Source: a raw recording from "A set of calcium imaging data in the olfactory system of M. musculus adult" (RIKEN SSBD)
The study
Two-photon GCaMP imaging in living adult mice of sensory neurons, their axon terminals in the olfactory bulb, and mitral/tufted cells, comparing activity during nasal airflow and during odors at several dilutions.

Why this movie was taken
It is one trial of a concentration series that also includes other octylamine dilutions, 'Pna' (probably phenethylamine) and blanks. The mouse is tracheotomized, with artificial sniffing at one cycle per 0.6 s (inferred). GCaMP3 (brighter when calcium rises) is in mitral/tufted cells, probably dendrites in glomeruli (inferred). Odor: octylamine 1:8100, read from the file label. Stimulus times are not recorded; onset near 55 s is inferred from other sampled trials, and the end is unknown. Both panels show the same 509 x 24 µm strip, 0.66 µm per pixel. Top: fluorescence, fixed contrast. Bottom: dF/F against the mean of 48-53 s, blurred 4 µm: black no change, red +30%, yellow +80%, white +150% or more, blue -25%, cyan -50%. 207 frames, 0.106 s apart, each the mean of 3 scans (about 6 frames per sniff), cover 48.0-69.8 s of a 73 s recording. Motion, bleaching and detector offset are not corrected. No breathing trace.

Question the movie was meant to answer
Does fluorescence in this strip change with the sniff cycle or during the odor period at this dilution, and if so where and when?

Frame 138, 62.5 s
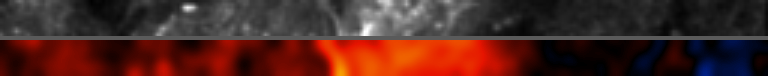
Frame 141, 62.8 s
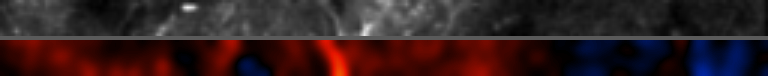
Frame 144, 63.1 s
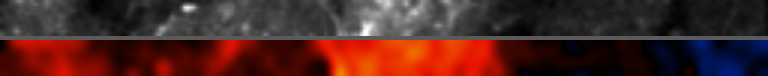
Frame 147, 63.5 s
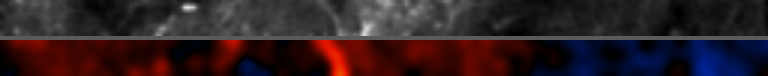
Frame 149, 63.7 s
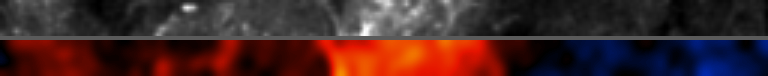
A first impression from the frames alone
The central glomerulus pulses more strongly after the odor than before or late in it, and keeps building instead of washing out. Frames: central peaks are about 31-34% in the last odor sniffs. They jump to about 40% at 62.5 s, once the far-end glomerulus and the neuropil beside the compact body have collapsed, then reach 43-49% by 65.5-66.7 s and stay at 42-48% to the end. Troughs also lift, from about 7-9% (62.3-63.5 s) to 12-18% (63.8-69.8 s). The pre-odor swing was only about 10% either side of baseline. Established: residual odor should fade as air clears, and glomeruli inhibit one another through interneurons. Inference: a build-up over several sniffs fits release from inhibition recruited by the strong responders, or raised excitability to airflow, better than simple washout. Earlier notes report that the centre fell below baseline at this time in one no-odor and one phenethylamine trial, so the effect may be specific to octylamine. It could be a rebound that reweights airflow responses after an odor.

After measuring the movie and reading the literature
One glomerulus pulses harder after weak octylamine ends
In 1 of 5 trials from one mouse, after a weak octylamine odor ended, one olfactory-bulb glomerulus pulsed about twice as strongly with each artificial sniff as before the odor for at least 7 seconds; the cause is untested, and the other four trials did not show it in that glomerulus.

This is one trial of five, from one mouse, with no repeat at the same dilution and no airflow or vapor trace, so the cause is untested.

What is seen: the central glomerulus responds to clean airflow, pulsing with each 0.6 s artificial sniff in all five trials. With octylamine 1:8100 it is first strongly excited (peak 72%) and declines to a mean near 21% late in odor. When the far-end glomerulus and the neuropil beside the compact body collapse around 62 s, it rises again. Peaks go from 31-33% to 43-48%, troughs from 8-9% to 13-18%. The sniff-locked swing is 15.9±0.7% before odor, 22.4±1.6% late in odor and 30.5±0.9% after. The mean stops rising at about 66.7 s, so the build-up ends in a plateau. Motion, saturation and gain do not explain it. Averaging and blur cannot create it, and the grey panel, independent of the dF/F baseline, shows the same doubling.

Evidence against a special meaning: in 0 of 4 other trials does this glomerulus do the same (means +2.6, +0.7, -3.3 and -8.5%). In the blank it rises about 20% in the stimulus window and then falls about 10% below baseline, so valve switching alone moves it. The post-odor profile resembles the blank 'on' and Pna profiles, not octylamine.

Evidence against a plain airflow change: the sign is opposite to the blank, and only this glomerulus, its borders and a left-end one grow. Its pulse peaks 33±2° (about 55 ms) earlier than before odor, against -12 to +5° in the other trials. However, mid-strip neuropil in this trial also shifts 21±4°, so the timing change is only partly specific.

The proposed release from inhibition is only partly supported. The sequence in time fits. But the far-end responder is about equally active at all three dilutions, and the centre was lowest at 1:2700, yet stays up only after 1:8100, where it had itself been excited. Persisting drive unmasked when competitors fall silent fits at least as well; whether that is lingering vapor or a circuit state cannot be told. After 1:300 a different glomerulus, slightly suppressed during odor, climbs to +48%.

Nearest known: long post-odor activity in mouse mitral/tufted glomeruli, with release from inhibition suggested, is published (PMC13066794), and non-monotonic dose responses are common (PMC11908152). What may be new is the sniff-resolved swing and phase of such a state. The source paper could not be found and is unchecked.

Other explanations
1. Lingering octylamine or a contaminant still driving C once competitors fall silent: about 30%. For: among octylamine trials C was strongly excited only here; its phase stays early, as during odor; an amine may stick to tubing (inference). Against: far and body ROIs, driven hardest, are near or below baseline by 62.6 s; clearing from 1:2700 and 1:300 should pass through the same low doses but did not raise C; the post-odor profile resembles the Pna profile (r 0.90), not octylamine (r -0.1 to -0.2).
2. Airflow change at valve closure, or trial-to-trial drift of airflow drive or brain state: about 25%. For: in the blank, C rises about 20% in the stimulus window and drops about 10% below baseline after it; the post-odor profile resembles the blank 'on' profile (r 0.82); one trial cannot exclude drift. Against: opposite sign to the blank; mid grows x1.56 in the blank 'on' period but x1.06 here; blank phase moves only -3 to -6°.
3. Motion, focus, saturation, averaging or display artefact: about 5%. Three-scan averaging and the 4 µm blur can lower the swing and mix neighbours within a few µm, but cannot create a doubled swing across a glomerulus in one trial of five processed alike; the grey panel, free of the dF/F step, shows it too. The 48-69.8 s excerpt hides what follows.

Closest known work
PMC13066794 (nearest; passages read): mouse M/T glomerular dendrites (GCaMP6f) have OFF responses distinct from and anticorrelated with ON responses, with odor information lasting through a 50 s interval; release from inhibition is proposed. Same: post-odor glomerular activity lasting seconds. Differs: awake mice, fixed concentrations, and no sniff-resolved analysis in the passages read. Left as possibly new: sniff-locked swing and phase of the post-odor state, in a glomerulus that was also excited during odor.
PMC11908152 (passages read): M/T glomeruli are often non-monotonic with concentration through inhibition. Fits C being more excited at 1:8100 than at 1:2700 or 1:300; the passages read do not treat the post-odor period.
PMC3578271 (passages read): OFF responses in juxtaglomerular neurons; differs in being transient and in interneurons.
PMC6397952 (passages read): some M/T cells signal concentration change between sniffs, almost all lowering firing to decrements; here output rose for many sniffs.
PMC3027679 (not opened, abstract only): nasal flow rate reshapes bulbar responses; bears on the airflow rival.

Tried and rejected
- Motion, saturation, general gain: rejected.
- Baseline normalisation alone: rejected; absolute grey swing also rises x1.9.
- Uniform airflow increase: disfavoured; C, its borders and the left glomerulus grow, other ROIs do not.
- Rebound proportional to suppression: disfavoured by 1:2700 and 1:300.
- 'Keeps building to the end': rejected; plateau after about 66.7 s.
- 'Octylamine specific': cannot be claimed; 2 of 3 octylamine trials lack it in C.
- Phase shift purely local to the growing glomeruli: not upheld; mid-strip neuropil shifts 21±4° too.

